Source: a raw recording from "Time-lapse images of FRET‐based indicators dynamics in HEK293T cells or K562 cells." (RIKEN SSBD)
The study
Clustered protocadherins are cell-surface adhesion proteins involved in neuronal self-recognition. The collection tests FRET indicators of protocadherin binding between cells, comparing original with optimized linkers and matched with mismatched pairs.

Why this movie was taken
It is one of several recordings of the matched pair with optimized linkers. Two separately transfected live HEK293T populations were co-cultured and imaged 24 h after mixing. One expresses mouse γB2 with the donor mTurquoise2 in EC1, the other γB2 with the acceptor Venus in EC5; both lack the intracellular domain. Top panel, cyan: donor (405 nm excitation). Bottom, yellow: Venus excited directly at 515 nm, not a FRET channel. Both show the same 27.6 x 7.2 µm field, 0.046 µm per displayed pixel (raw 0.138), in one confocal plane. There are 60 frames about 1.04 s apart, 0 to 61.2 s. Between frames 10 (9.3 s) and 11 (10.4 s) a brief 515 nm pulse was aimed at an undrawn circle 2.8 µm wide, centred about 46% from the left and 50% from the top of each panel. Images are lightly smoothed, with fixed contrast per channel and no drift or fading correction. In this assay, donor brightening in the bleached spot would indicate FRET.

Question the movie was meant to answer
How do the donor and acceptor signals at the contact compare before and after the pulse, inside and outside the targeted circle?

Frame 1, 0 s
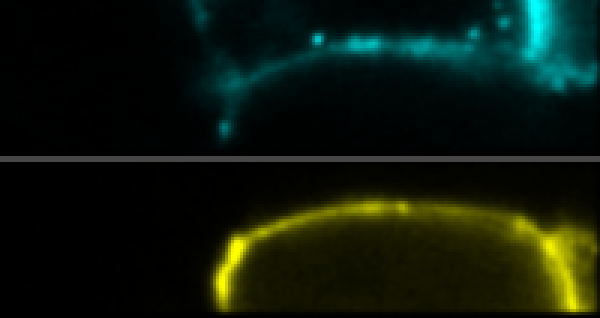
Protocadherin γB2 spans the plasma membrane, and six extracellular cadherin domains (EC1 to EC6) project into the gap between cells. From other work, matched clustered protocadherins bind head-to-tail through EC1–EC4, while cis contacts near the membrane help build larger arrays (PMC5106212). In neurons this matching supports self-recognition. Here HEK293T cells display it at a simple contact, and deletion of the intracellular domain, which holds these proteins inside cells (PMC4660814), probably favours surface delivery.

Antiparallel binding should bring mTurquoise2 in EC1 of one cell near Venus in EC5 of its partner, so bound donors could lose energy to Venus. The pulse will destroy Venus locally; paired donors should then brighten.

Before the pulse, the contact looks established: the donor cell's lower edge follows the domed Venus cell, and both signals share one arc. Donor protein is patchy along it, with two denser stretches near the crest and puncta nearby, perhaps vesicles or membrane folds. Venus protein is continuous but brighter on the cell's flanks than along the arc, so it is not obviously concentrated at the contact; a strand of donor membrane beside the left flank means that flank is not cleanly contact-free either. The target covers the arc's sloping left shoulder, where both proteins are present. Overlap shows apposition; it cannot yet prove binding or FRET.

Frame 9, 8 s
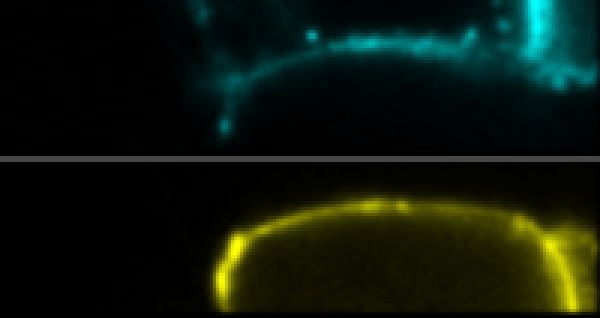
The contact holds its form through the pre-pulse baseline. Both membranes keep the same arc, and Venus-tagged γB2 keeps its profile, with bright flanks and a thinner, continuous crest, so nothing is being visibly redistributed over seconds. Venus fades slightly, by about 6% in the target and by several per cent along the rest of the arc, probably because imaging at 515 nm slowly bleaches it. The donor there stays level, so this small acceptor loss is not yet visible as unquenching, and a sudden change after the pulse could be attributed to it.

The donor cell is less static. A gap separates its two dense crest stretches until 3 s, then fills at about 4 s, within one frame, and stays bridged, while Venus beneath does not change. Added donor membrane entering the plane, or a small cluster, would explain so fast a step. The punctum above the left end of the crest stays put until about 5 s, then shifts roughly 0.4 µm toward the shoulder and into the donor cell. The punctum at the crest's right end becomes a short streak joined to the membrane. These could be vesicles or moving membrane folds; one plane cannot separate them. Such movements could mimic local donor brightening, though the left punctum remains outside the target.

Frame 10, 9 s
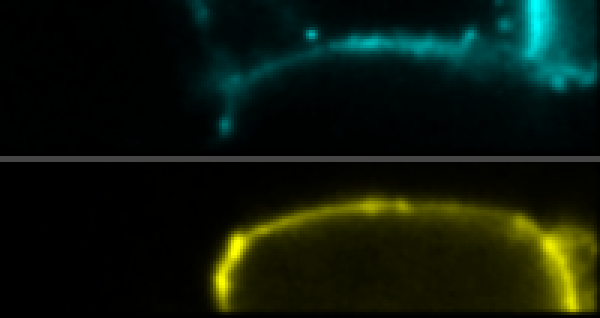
The contact is still at its resting balance in this last frame before the pulse. Both cells keep the same arc, and neither γB2 fusion changes on the left shoulder beyond ordinary flicker since the previous frame. Venus in the target has lost only about 7% since the recording began, and the donor there is thin but steady. Any donors paired with Venus should still be quenched, so this is the level to compare with the next frame.

Outside the target, the donor puncta and the streak at the crest's right end hold their places, and the crest gap stays bridged. Donor and Venus are both locally denser near the crest, which could reflect trans-bound γB2 collecting there or simply folded membrane. Donor-bearing membrane also runs down the Venus cell's left flank, so that bright flank is a poor contact-free reference for judging Venus enrichment. Binding remains untested until Venus is removed.

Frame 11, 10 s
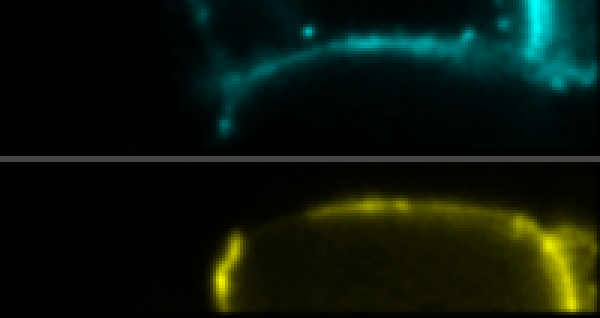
Destroying Venus on the left shoulder has released the neighbouring donor from quenching, the response expected if γB2 molecules are bound across this contact. The Venus cell's arc loses about 90% of its signal in the target, over a stretch about 3.5 µm long between half-levels, somewhat wider than the circle; its membrane is probably intact because the donor cell still traces the same contour. Along that stretch mTurquoise2 rises by nearly half, whereas the crest and right side stay close to their earlier level. Donor in EC1 therefore probably lay within several nanometres of Venus in EC5, as in antiparallel trans dimers.

The pulse reaches beyond the circle: Venus also falls by about a third at the top of the left flank and by about 13% along the crest, fading out toward the right shoulder, which fits spread of light. Still, the gap's clear edges suggest little lateral mixing within about a second.

The left punctum moves slightly deeper into the donor cell and stays outside the target, so it does not explain the donor rise. Nor does a cyan-emitting Venus photoproduct fit well: at the top of the left flank about as much Venus is lost, yet the cyan signal rises only about a fifth as much. Light-induced brightening of cyan proteins themselves, 10–15% for CFP and Cerulean (PMC3072413), could contribute but looks too small.

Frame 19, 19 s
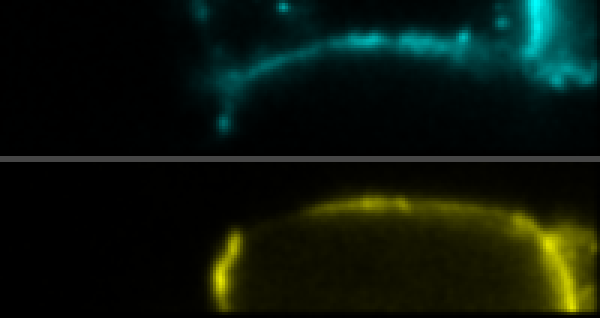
The contact stays unquenched because no measurable fresh Venus-γB2 enters the bleached stretch. About 9 s after the pulse, the left-shoulder gap keeps both edges, the faint Venus in it is what the pulse left behind, and mTurquoise2 there holds its raised level. Freely diffusing membrane proteins would often partly refill a gap this wide in this time, so something restrains γB2; trans binding, cis packing or simple crowding could do it. In HEK293 cells the related γB4, also lacking its intracellular domain, assembles into ordered arrays between cells (PMC11830823). The sustained donor rise fits lasting acceptor loss and argues against a brief flash.

Outside the target, the gap between the donor cell's dense crest stretches reopens at about 18 s, within one frame, at the place where it lay in the first 3 s. Venus shows no matching break, so the donor signal that had bridged it was probably a local membrane fold or cluster that moved away. The streak at the crest's right end has slid about half a micrometre along the contact toward the crest. The left punctum lingers until 16 s, then appears to run about 1.3 µm into the donor cell in 3 s. That speed favours a motor-driven vesicle over a membrane fold, although a second punctum briefly appears nearby and the two could be confused.

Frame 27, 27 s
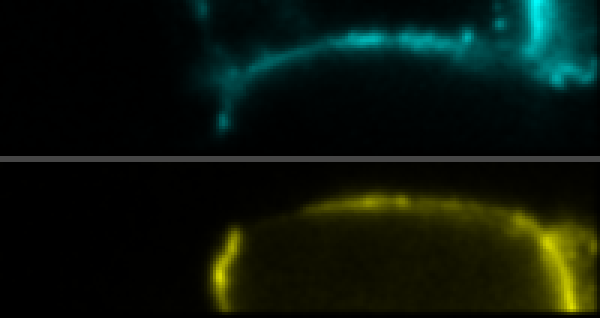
The contact is holding its unquenched state because the bleached Venus-γB2 is not being measurably replaced. About 17 s after the pulse, Venus on the left shoulder is only the residue left by bleaching, fading in step with unbleached Venus on the crest, and the gap keeps its length. Its crest-side edge has stayed in place and broadened by less than 0.1 µm, so effective diffusion is probably near 0.001 µm²/s or below, very slow for a free membrane protein and compatible with binding in trans and packing in cis.

Donor-tagged γB2 in the target stays continuous without a clear decline, as expected while its partners cannot accept energy. The reopened crest gap also persists, so those dense stretches now rearrange slowly. Both membranes have meanwhile moved together by about 0.3 µm toward the donor cell, so the contact shifts without coming apart.

The left donor punctum continues away from the contact and leaves view by 22 s, fitting directed vesicle transport, though loss from the plane is possible.

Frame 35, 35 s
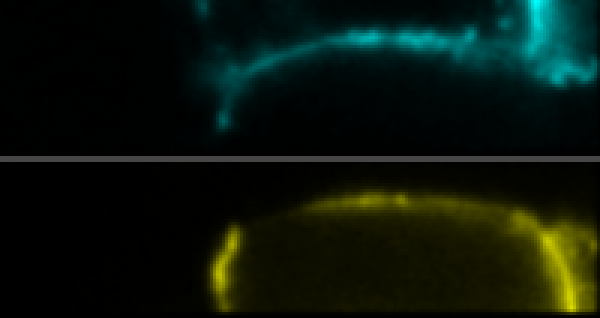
The contact changes little over these 8 s: γB2 stays put, and the bleached stretch remains without a working acceptor. About 25 s after the pulse, Venus on the left shoulder is still only the bleaching residue, with no clear advance from either the dense flank or the crest. The unchanged crest-side edge keeps effective diffusion at or below about 0.001 µm²/s.

Donor γB2 along that shoulder remains a continuous line at about its post-pulse level, as expected if its partners are still bound but dark. Slow exchange alone does not prove trans binding: cis packing or crowding could hold γB2 just as well, and no contact-free membrane was bleached for comparison.

Outside the target, both donor crest clusters and the Venus patch on the right shoulder keep their places along the contour. Venus there goes on fading slowly, probably from imaging, while crest donor shows no step, so the sharp donor rise remains specific to the bleached region.

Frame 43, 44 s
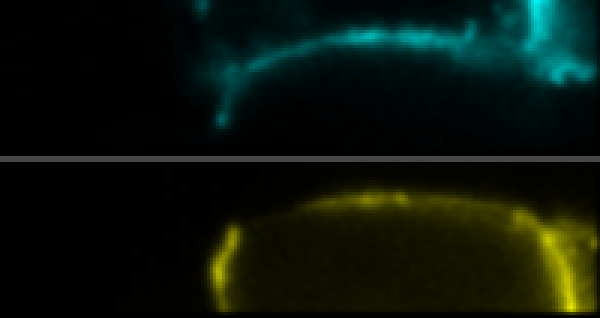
The contact remains in its post-bleach state: the Venus cell supplies no measurable intact γB2 to the left shoulder, so donors there have regained few, if any, working acceptors. About 34 s after the pulse, Venus there is still only the residue. mTurquoise2 stays continuous near its first post-pulse level, although it has slipped by several per cent from its peak near 20–27 s; with no Venus returning, slow donor bleaching explains this better than renewed quenching. A modest shift of the donor line near its lower left end is too small to count as loss of binding.

The gap's edge against the dense left flank is a poor gauge of diffusion, because Venus was already denser on the flank before the pulse. The crest-side edge has no such step and has not moved, so it gives the better evidence that γB2 is restrained; it does not identify the restraint.

Outside the target, the crest's donor clusters blend slightly at their gap, and donor-rich membrane beyond the right shoulder changes its folded outline, probably by ruffling. Neither movement comes with a matching Venus change along the arc, so they look like local donor-cell membrane dynamics, not altered pairing.

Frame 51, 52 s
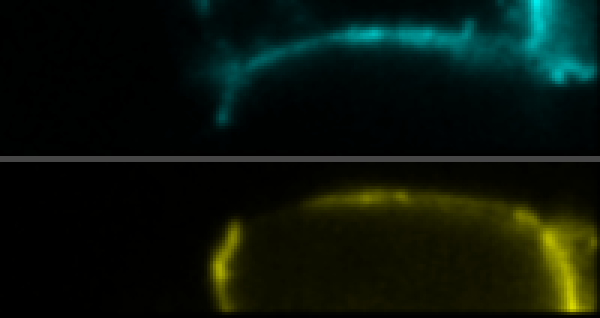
The contact remains locally unquenched because the Venus cell brings no measurable intact γB2 into the bleached shoulder. About 42 s after the pulse, only the faint bleaching residue links the flank to the crest, and neither edge advances beyond flicker. No bright Venus punctum arrives there either, so vesicle delivery adds no obvious new acceptor on this timescale.

mTurquoise2 along the shoulder stays continuous near its raised level, as expected while local acceptors are dark. This does not show that the same donors remain there: any donor diffusing in would also meet bleached partners and stay bright. Slow exchange is therefore supported only for Venus-γB2.

At the crest, two small Venus spots about 1.5 µm apart hold their places. One lies beneath a dense donor stretch, the other near the edge of its neighbour, so shared clustering is at most partial. The donor gap between them remains visible but shallow, at about its depth of 8 s ago.

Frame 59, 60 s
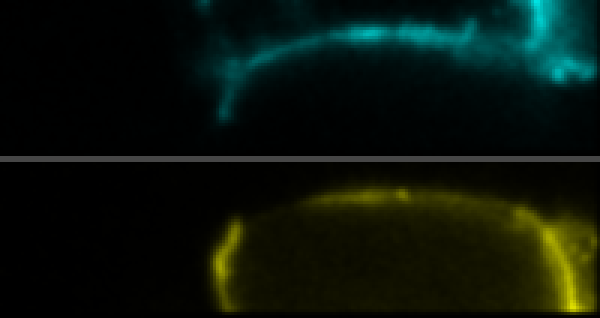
The contact nears the end of the recording with its left shoulder still unquenched: about 50 s after the pulse, no measurable intact Venus-γB2 has returned there, and neither edge of the gap has clearly advanced. mTurquoise2 along the shoulder remains a continuous line about 40% above its pre-pulse level, having slipped by roughly a tenth from its peak, while crest donor is almost unchanged. Donor bleaching may show more clearly here because no acceptor is left; on the crest, gradual Venus fading could offset it by relieving some quenching. Local acceptor loss with a lasting, local donor gain supports FRET across matched γB2, probably from antiparallel trans dimers; a mismatched pair bleached the same way would be the key comparison.

The most conspicuous new movement lies far from the target. Beyond the Venus cell's right flank, a Venus punctum stretches into a streak by 59 s and forms a hook or pair of spots at 60 s, reaching roughly 0.8 µm from its earlier position. This could be a tubulating or dividing vesicle, or a membrane fold entering the plane. The nearby arc does not change with it, so it probably reflects local membrane traffic or ruffling rather than altered adhesion.

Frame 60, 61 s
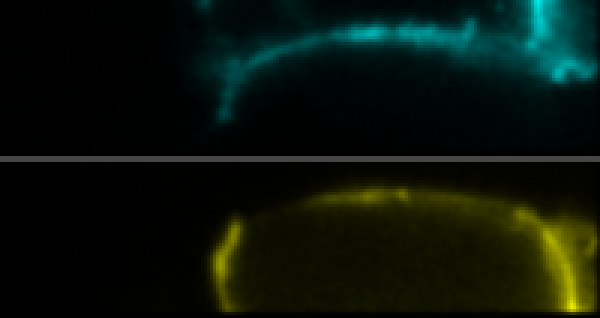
The contact does not change in this last second. The left shoulder still has only the residue of intact Venus-γB2 about 51 s after the pulse, and mTurquoise2 there stays continuous near its raised level. The acceptor loss and donor gain therefore both last to the end of the recording, consistent with matched γB2 bound in trans.

Beyond the Venus cell's right flank, the hook or pair of spots seen at 60 s is now one short, curved streak, with its inner part gone. Such a quick reversal makes a dividing vesicle less likely; a flexible tubule or membrane fold moving through the plane fits better, though loss of one spot from focus is possible. The donor cell's folded membrane beyond the right shoulder keeps its outline within flicker. The flank and arc keep their shape, so the streak's movement does not indicate a change in adhesion.

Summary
Protocadherin γB2 on two HEK293T cells faces its partner across a shared contact. Matched molecules should bind antiparallel, bringing mTurquoise2 in EC1 close enough to Venus in EC5 to be quenched. Through 9.3 s both cells kept the same arc, with both fusions on the left shoulder and only slow Venus fading. At 10.4 s Venus there had fallen by about 90% and donor along the same stretch was nearly half as bright again, as expected when quenched donors lose their acceptor. That state lasted to 61 s with no measurable Venus return. The gap stayed about 3.5 µm long, somewhat wider than the 2.8 µm target.

Elsewhere, a donor punctum left the contact between about 16 and 22 s, probably as a vesicle, and membrane beyond the right shoulder ruffled. Both cells' membranes also moved together by roughly 0.5–0.7 µm toward the donor cell along the arc, but by only about 0.3 µm in the donor membrane beyond the right shoulder, so stage drift alone does not explain it and the contact probably changed shape too. Venus outside the target faded by about 30% on the crest after the pulse, probably from imaging.

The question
The movie answers clearly for direction and size of change, less fully for FRET. Following the contour and subtracting background, Venus inside the target falls by about 89% and donor rises by about 47% between frames 10 (9.3 s) and 11 (10.4 s). At 60 s the donor is still about 40% up, slightly below its peak, and Venus has not recovered. Outside, donor at the crest and right shoulder changes by only a few per cent. Venus there is not wholly spared: it drops by about a third at the top of the left flank and 13% along the crest, with little step toward the right shoulder, because the bleach spread. This local, opposite change supports FRET, probably from γB2 bound in trans; taken at face value it is an apparent efficiency near 0.3. Three other optimized-linker recordings show a similar donor rise (about 45–50%), and one original-linker recording a smaller one (about 18%). A cyan-emitting photoproduct is unlikely to be the main cause, because the top of the left flank lost about as much Venus with only a fifth of the cyan gain. Direct light-induced brightening of the donor, 10–15% for CFP and Cerulean (PMC3072413), was not tested for mTurquoise2 here. Donor-only, acceptor-only and mismatched controls are still needed.

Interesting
1. Venus-γB2 does not measurably refill the gap in 51 s, and the crest-side edge stays in place, so effective diffusion is about 0.001 µm²/s or less. Trans binding, cis packing or crowding could restrain it; related γB4 without its intracellular domain forms ordered arrays between HEK293 cells (PMC11830823). I am confident of the lack of refilling, not of its cause. Test: bleach contact and contact-free membrane, with binding-interface mutants.

2. The crest has two dense donor stretches, and the gap between them lies between two small Venus spots roughly 1.5 µm apart. The gap is open for the first 3 s, bridged abruptly at about 4 s, reopened abruptly at about 18 s, and then persists, somewhat shallower after 35 s. Venus does not change with either step, so a fold or mobile cluster in the donor cell alone is the simplest reading; confidence is moderate. Test: add a neutral membrane dye and use super-resolution imaging.

3. Donor membrane beside the Venus-dense left flank begins as a faint strand ending in a punctum and looks like a more continuous thread by 52–61 s, as the punctum dims and the strand brightens slightly. Adhesion may be extending there, the thread may be moving into the plane, or fading Venus on that flank may be unquenching it; confidence is low. Test: z-stacks, and bleaching Venus on that flank.

